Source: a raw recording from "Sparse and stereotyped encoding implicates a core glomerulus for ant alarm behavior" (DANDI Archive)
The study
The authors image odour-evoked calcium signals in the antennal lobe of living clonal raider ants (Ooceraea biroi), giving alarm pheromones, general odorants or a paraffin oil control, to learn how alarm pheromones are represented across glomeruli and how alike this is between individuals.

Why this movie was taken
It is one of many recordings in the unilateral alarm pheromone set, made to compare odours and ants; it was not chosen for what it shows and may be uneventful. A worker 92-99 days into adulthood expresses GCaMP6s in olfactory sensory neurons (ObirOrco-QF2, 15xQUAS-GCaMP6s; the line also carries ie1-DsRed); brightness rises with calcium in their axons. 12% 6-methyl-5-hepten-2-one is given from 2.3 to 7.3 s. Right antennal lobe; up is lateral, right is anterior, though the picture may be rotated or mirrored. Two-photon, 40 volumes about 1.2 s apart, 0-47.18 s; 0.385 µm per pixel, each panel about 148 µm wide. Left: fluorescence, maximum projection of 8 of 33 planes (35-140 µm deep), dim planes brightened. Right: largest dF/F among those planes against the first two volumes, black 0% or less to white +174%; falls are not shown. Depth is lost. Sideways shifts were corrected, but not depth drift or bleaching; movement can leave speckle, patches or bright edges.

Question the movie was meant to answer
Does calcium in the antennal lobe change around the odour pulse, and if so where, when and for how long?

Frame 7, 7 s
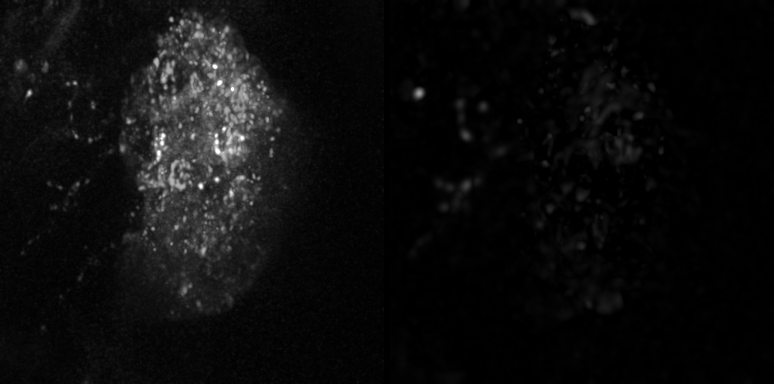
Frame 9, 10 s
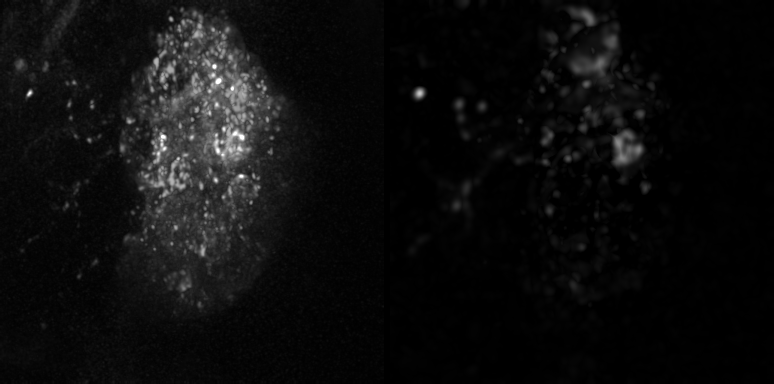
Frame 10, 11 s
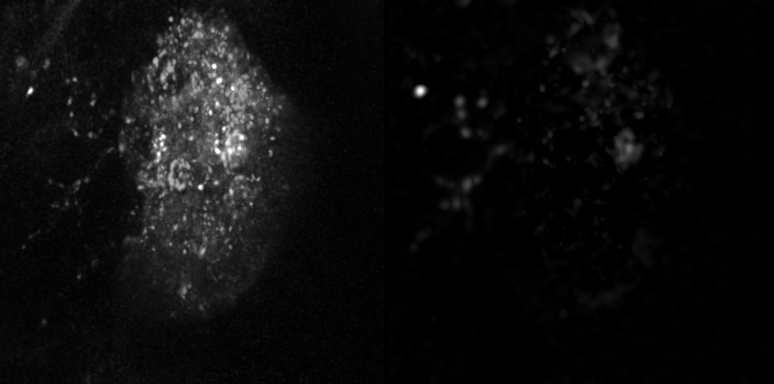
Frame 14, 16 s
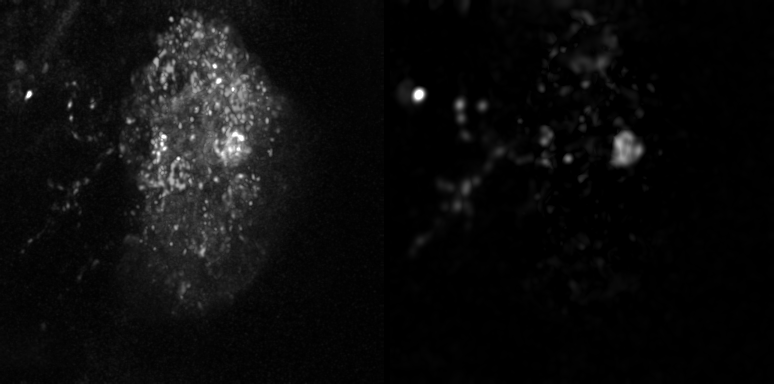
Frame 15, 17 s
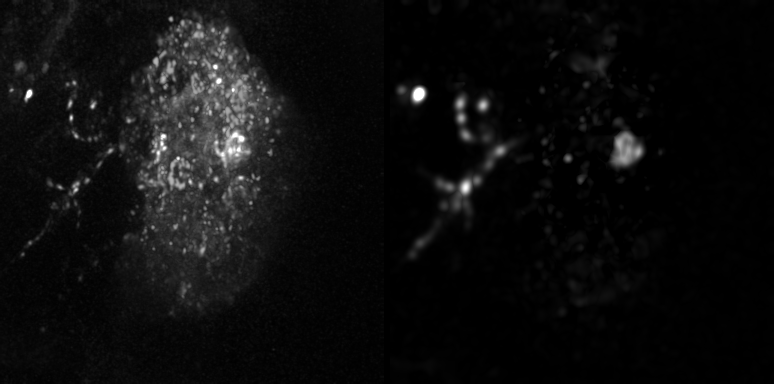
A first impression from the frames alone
Sensory input to one glomerulus builds for over 10 s and is still raised about 40 s after a 5 s pulse. Seen: the terminals separate from the movement speckle at 6-8 s. They keep brightening after the pulse ends, through 10, 11 and 16 s, and stay bright in the fluorescence to 47 s. In still volumes (35-36, 41-42 s) this patch is almost alone above baseline. Established: GCaMP6s decay alone should not allow a rise this late or a plateau this long. Inference: odorant lingers at the antenna, this receptor type keeps firing after the odour, or calcium clears slowly in these axons. For an alarm compound, a long-lasting input could keep the ant aroused after the source has gone. The notes report a similar slow rise in a second trial and in two other ants.

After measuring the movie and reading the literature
One smell channel stays active after the puff
In 4 of 4 recordings from three clonal raider ants, a 5-second puff of one alarm odour raised calcium in one similarly placed smell-processing unit, mostly after the puff had ended, and it was still raised about 40 seconds later, but whether the odour itself lingered was not measured.

Three tests that would settle this could not be run: paraffin oil trials, an odour measurement at the antenna, and single-plane depth-registered traces. Within those limits the core is real. In 4 of 4 trials with 6-methyl-5-hepten-2-one, from 3 ants, receptor-neuron terminals at one similar anterior site brighten mostly after the 5 s pulse and are still bright at the end. Only 6-30% of the maximum is present when the valve closes. In the stillest volumes at 35-48 s, fluorescence is 40-82% above baseline.

The reader's wording needs narrowing. A rise lasting over 10 s is clean in 1 of 4 movies (rec_15999954, about 11 s); rec_15995763 takes 8.5 s, and in the main movie and its repeat the later climb rises with movement. In the main movie late dF/F swings are mostly movement (r = -0.93); still volumes show partial decay, from about 85% at 17 s to 36-56% at 31-42 s.

Could the projection have made it? It can add false brightening, since dF/F is the largest ratio among 8 of 33 planes. Against a strict control that selects the brightest pixels in 60 random patches, the site beats all patches in 4 of 4 trials at 9-17 s, 3 of 4 at 19-30 s and 3 of 4 at 35-48 s. The failures are the main movie in the middle window and, narrowly, rec_15995763 in the last. A repeated place and time course makes artefact unlikely as the main cause, about 10%.

Why the signal lasts is untested. The indicator alone should be near 4% by 20 s. Glomeruli responding to two other odours also peak late and take 8-19 s to halve, which suggests late delivery or slow clearance common to the preparation. In the same ant 4 of 4 responses to 4-methyl-3-hexanol decay, but in another ant 1 of 2 glomeruli responding to 4-methyl-3-heptanone stays high, so persistence cannot be called odour-specific. Structures outside the lobe in the main movie also rise late and then recover. I favour odour outlasting the valve pulse (50%) over intrinsic persistence (25%). Prolonged arousal is speculation; no behaviour was recorded.

The source paper was not readable and probably plots these time courses. The nearest paper opened, PMC11265976, reports slower decline of 3-hexanone signals in one glomerulus of older ants. Prolonged receptor-axon calcium is known in Drosophila. What is left as new is this odour and site in 3 ants, and the length.

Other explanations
1) Movement, depth drift or projection. Each movie is a maximum over 8 of 33 planes, and the dF/F panel is the maximum of plane-wise ratios, so tissue entering a sampled plane can mimic a rise. It does produce much of the main movie's dF/F swings (r = -0.93), and crude regression flattens that trace to about 30-48%. The main movie fails the strict control at 19-30 s and rec_15995763 is borderline at 35-48 s. Against it as main cause: same site and timing in 4 of 4 trials, early passes in 4 of 4, and two movies without a negative movement link. 10%.
2) GCaMP6s decay alone. Rejected by the calculation in a check.
3) Late or lingering odour. For: every other responding glomerulus measured also peaks late and falls slowly; no odour time-course measurement in the Methods passages read. Against: 4 of 4 other-odour responses in the same ant decay. 50%.
4) Receptor-intrinsic persistence. Fits one site in 3 ants; no spike or odour record. 25%.
5) Slow axonal calcium clearance. The overlapping area in the same ant falls from 66% to 1% dF/F with 4-methyl-3-hexanol, against it only if the glomerulus is the same, which a depth projection cannot show. 10%.
6) Oil-evoked or spontaneous rise. Repeated place and timing argue against it; oil untested. 5%.

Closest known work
Nearest: PMC11265976 (opened). Same species, line and method; 3-hexanone signals in glomerulus PGb decline more slowly in old than young ants. Differs: 6-methyl-5-hepten-2-one is not in its imaging panel, and the passages read do not describe a rise continuing after the pulse. Left as new against it: this odour, this site, and about 40 s of persistence.
PMC5960692 (opened): Drosophila receptor-neuron axon calcium classed as on, off or prolonged beyond a 10 s odour. Same kind of phenomenon; other species.
PMC4994068 (opened): Drosophila; strong pulses give firing that outlasts the odour, with prolonged presynaptic calcium. Differs: seconds.
PMC2841603 (opened): Camponotus projection neurons; some prolonged tonic responses, return over several seconds. Differs: second-order cells.
PMC3499765 (opened): receptor-dependent dynamics in Drosophila sensory neurons, short pulses.
PMC9941220 (opened): O. biroi alarm pheromone behaviour; no relevant passage returned.
PMC13733831 (abstract only): spontaneous calcium in developing ants.

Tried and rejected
Indicator decay alone. Duplicate frames (none). Whole-lobe brightening (it dims). Movement as the whole cause, though it limits two movies. The main movie's dF/F swings and final rise as calcium: rejected. A climb of over 10 s as a general property: narrowed to 1 of 4 clean. Odour-specific persistence: dropped, because one 4-methyl-3-heptanone glomerulus also stays high in the stillest volumes; a regression had taken it to near or below zero in fluorescence, so it is unresolved. 'Only one place active': structures outside the lobe in the main movie also rise, peak at about 18-19 s and are back to 1-3% of peak by the end, and other lobe spots stay high in rec_15996225 (e.g. 80-85% dF/F late), where movement is strong. Matching the slow glomerulus to one responding to 4-methyl-3-hexanol: not possible in projection.

